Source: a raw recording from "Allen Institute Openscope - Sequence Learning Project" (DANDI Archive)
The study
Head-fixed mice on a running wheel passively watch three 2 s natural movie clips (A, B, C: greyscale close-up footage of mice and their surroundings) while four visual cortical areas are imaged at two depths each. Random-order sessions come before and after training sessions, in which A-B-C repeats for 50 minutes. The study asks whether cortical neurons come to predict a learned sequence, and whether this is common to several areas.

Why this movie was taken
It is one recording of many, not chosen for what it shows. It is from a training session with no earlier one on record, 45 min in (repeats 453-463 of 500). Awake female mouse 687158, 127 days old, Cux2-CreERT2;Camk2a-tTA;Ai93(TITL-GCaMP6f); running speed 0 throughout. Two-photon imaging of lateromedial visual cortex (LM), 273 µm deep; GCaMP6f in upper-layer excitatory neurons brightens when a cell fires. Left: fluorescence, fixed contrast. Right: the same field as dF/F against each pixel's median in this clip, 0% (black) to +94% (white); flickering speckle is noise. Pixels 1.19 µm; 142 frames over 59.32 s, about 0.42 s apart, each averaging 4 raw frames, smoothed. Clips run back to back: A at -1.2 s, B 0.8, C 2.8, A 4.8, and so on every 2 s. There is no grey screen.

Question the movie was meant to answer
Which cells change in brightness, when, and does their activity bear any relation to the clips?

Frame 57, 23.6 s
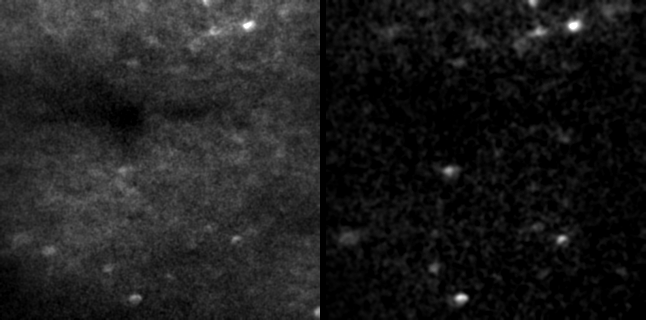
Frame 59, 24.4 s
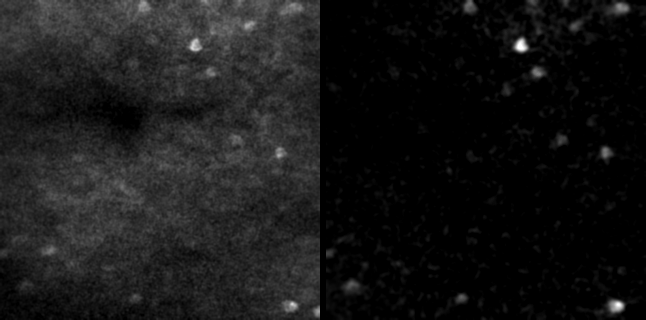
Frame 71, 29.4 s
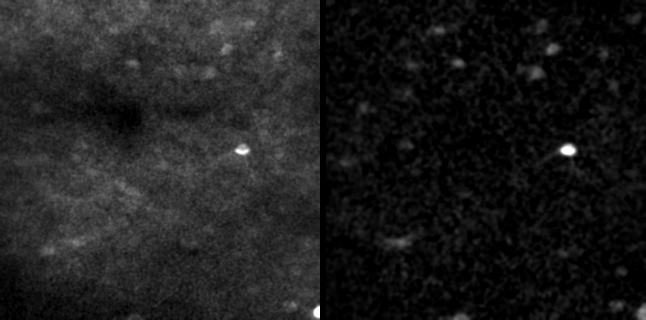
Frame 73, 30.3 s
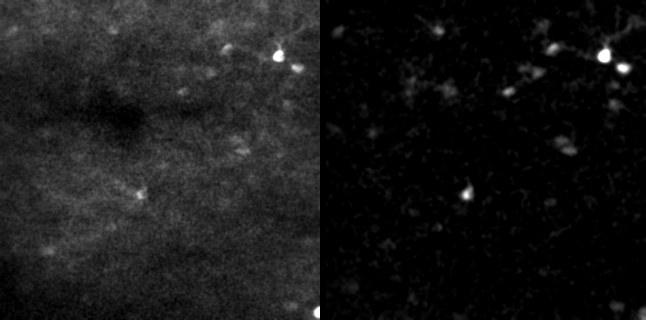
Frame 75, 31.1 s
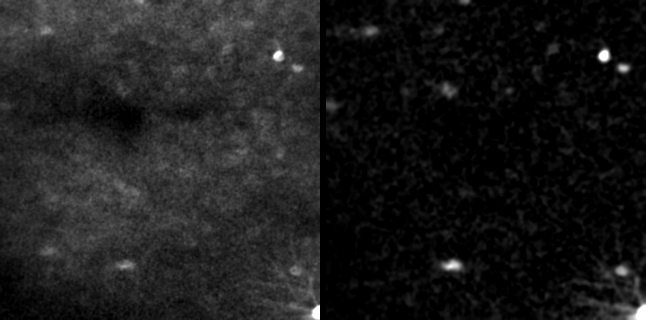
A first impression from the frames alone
Three clip-linked neurons drop out together while a different, denser set of cells takes over, then all three return. Seen: the left neighbour fires in Bs 1-4 and again only in the tenth. The left-edge neuron fires clearly in Cs near 9.7, 15.6 and 21.5 s, then again at 57.2 s with at most faint activity between. The bottom-centre neuron's late-C firing stops after 22.7 s and resumes at 46.7 s, apart from a barely detectable rise near 40.4 s. Their shared gap matches the densest period of the clip, about 23-42 s, when the upper-right and bottom-right neurons burst. The notes treat these misses cell by cell. A shared gap suggests a slow switch between ensembles or a change of state that gates several clip-linked cells at once (inference). Focal drift is an alternative, but the steadily bright lower-left soma and the vessel stay visible throughout. Only three cells support this, and they were picked after seeing their timing.

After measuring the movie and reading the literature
Some clip-responding cells go quiet during a busy spell
For about 20 seconds of a minute of an endlessly repeated film sequence, a motionless mouse's visual area became two to three times busier with mostly different cells, while a few cells that had been responding to particular moments of the film fell silent and then fired again, although it is not proven that they fell silent together for one reason.

The tests that would show a shared switch either went against it or could not be run. The three named cells do not miss together beyond chance (p 0.12; 0.10-0.34 across thresholds 0.2-0.35). When cells are chosen as clip-locked without looking at the bout, 2 of 8 are silent in it, no more than in other windows (0 of 6 to 6 of 10). Pupil, gaze, neighbouring planes and the other 490 repeats were not available.

What is seen is still of interest. For about twenty seconds LM in a motionless mouse becomes two to three times busier: 9.6 active cells per frame, against 3.6 before and 2.0 after, of 106 detected. The rise survives threshold changes and removal of the brightest cells. It lies mostly in the upper field; the lower field keeps its rate. Cells active in the bout are largely not those active before or after it (Spearman -0.44 each way).

Of six clip-linked cells followed by hand, two behave as the reader says. The left neighbour fires in Bs 1-4, is silent in Bs 5-9, and fires in the tenth. The left-edge cell fires in Cs to 21.5 s and then at 57.2 s. Three are partial: the bottom-centre cell fires inside the window at 42.5 s, another left-edge cell at 27.3 s, and a late-C cell returns only weakly. The sixth, (189,138), responds to C onset straight through. The return of the earlier population pattern is small without five of these cells (difference 0.046, 95% 0.008 to 0.089) and comes mainly in the tenth repeat.

Focus is an unlikely cause. Structure where the silent cells lie, a steady soma and brightness hold constant; a small dip elsewhere may be residue of active cells. The same test flags a step in rec_16015244, the one movie that resembles this one. Averaging and smoothing could not create the gap, but a one-minute excerpt can make an ordinary gap look special.

None of five other movies shows drop-out and return. Two training movies from other mice keep a stable clip pattern.

The likeliest reading, about 50% and inferred, is a slow change of internal state together with unreliable single-cell responses. Opposing populations tied to pupil size on this timescale are known (Okun 2019, PMC6458908), and pupil change lowers similarity between film repeats (PMC9481246). A gaze shift remains open, since the bout carries a weak clip-locked pattern of its own (p 0.018). No source paper was found. What is left as new is at most one example in LM.

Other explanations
1. Independent unreliable responses, chosen after seeing their timing, during an unrelated busy spell (about 25%). For: three-cell miss test p 0.12; five-cell result depends on threshold (variance p 0.009-0.12); held-out silence 2 of 8, within the range of other windows (0 of 6 to 6 of 10). Against: variance p is 0.009-0.036 for thresholds 0.15-0.3, and the early-late minus early-mid difference stays just above zero without the picked cells (0.008 to 0.089).

2. A sustained shift of eye position, placing the same clips on other receptive fields (about 20%). For: predicts loss of some locked cells, gain of others, spatially biased recruitment (preference against vertical position rho -0.29, p 0.0025; Moran p only 0.07), and reversal. Against: intermingled silent and recruited cells, an unaffected C cell, and a tripled rate. Needs eye tracking; could not be run.

3. Focal drift (about 4%). For: masked correlation dips from 0.955 to 0.945 at 29-41 s over the field, more in the upper right. Against: no dip in the lower left, constant steady soma and brightness, no lateral shift. The dip may be residue of active cells (inference).

4. Aberrant activity of GCaMP lines (about 1%). Events are staggered and cell-specific, not field-wide flashes; two cells do burst for many seconds.

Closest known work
NEAREST: PMC6458908 (opened at passages; Okun 2019). At 0.03 Hz, 65% of neurons cohere with pupil area, in two populations about pi apart; many neurons are anticorrelated with population rate on slow timescales only. Same: timescale and opposing populations in head-fixed mice. Differs: electrophysiology, mainly prefrontal, not cells locked to a repeated film. Left as new: at most an example in identified LM cells under a repeated sequence.

PMC9481246 (opened at passages; Sadeh & Clopath 2022): similarity between natural-film repeats falls as pupil size differs, modelled as behaviour acting independently of stimulus drive. Differs: repeat-level statistics, no reversible bout in identified LM cells.

PMC12021030 (opened at passages; Yang 2025): spiking cascades in stationary, visually stimulated mice alternate populations and change encoding. Differs: 3-10 s cycles, images and gratings.

PMC11839951 (opened at passages): three LFP states during a natural film, dwell about 1.5 s, tied to pupil and face motion. Differs: timescale.

PMC8397750 (opened at passages; Xia 2021): film responses keep timing but change gain, with coordinated gain. Differs: week-to-week focus, V1.

PMC8397766 (opened at passages; Marks & Goard 2021): drift of film responses over weeks; large eye movements rare; pupil size correlates with gain (r 0.31). Weakens but does not exclude the gaze rival.

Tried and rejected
- Held-out selection of locked cells for every three-repeat window: the middle window is not exceptional (2 of 8 silent; others 0 of 6 to 6 of 10). This went against the finding.
- Coincidence of misses by exact cyclic shift over five hit thresholds: three named cells never below p 0.10 for all-miss repeats; variance p 0.04-0.30.
- Complete gate on clip-linked cells: rejected by (189,138).
- A separate re-selection outside the window: of 6 locked cells, 3 had no matching template inside it, 2 kept it (0.89, 0.88), 1 partly (0.58).
- Expected counts: cells with 5-6 outside onsets and none inside had 2.6-3.2 expected; modest for any one cell, and other cells kept firing.
- Simple continuous drift: early-late similarity exceeds early-mid, but only narrowly without the picked cells.
- Drift, jitter, focus and brightness in the main movie: only a small correlation dip, absent where the silent cells lie.
- rec_16015244 as a clean replicate: rejected for its focus/brightness step.
- Not runnable: pupil and gaze regression, other planes, the other 490 repeats.

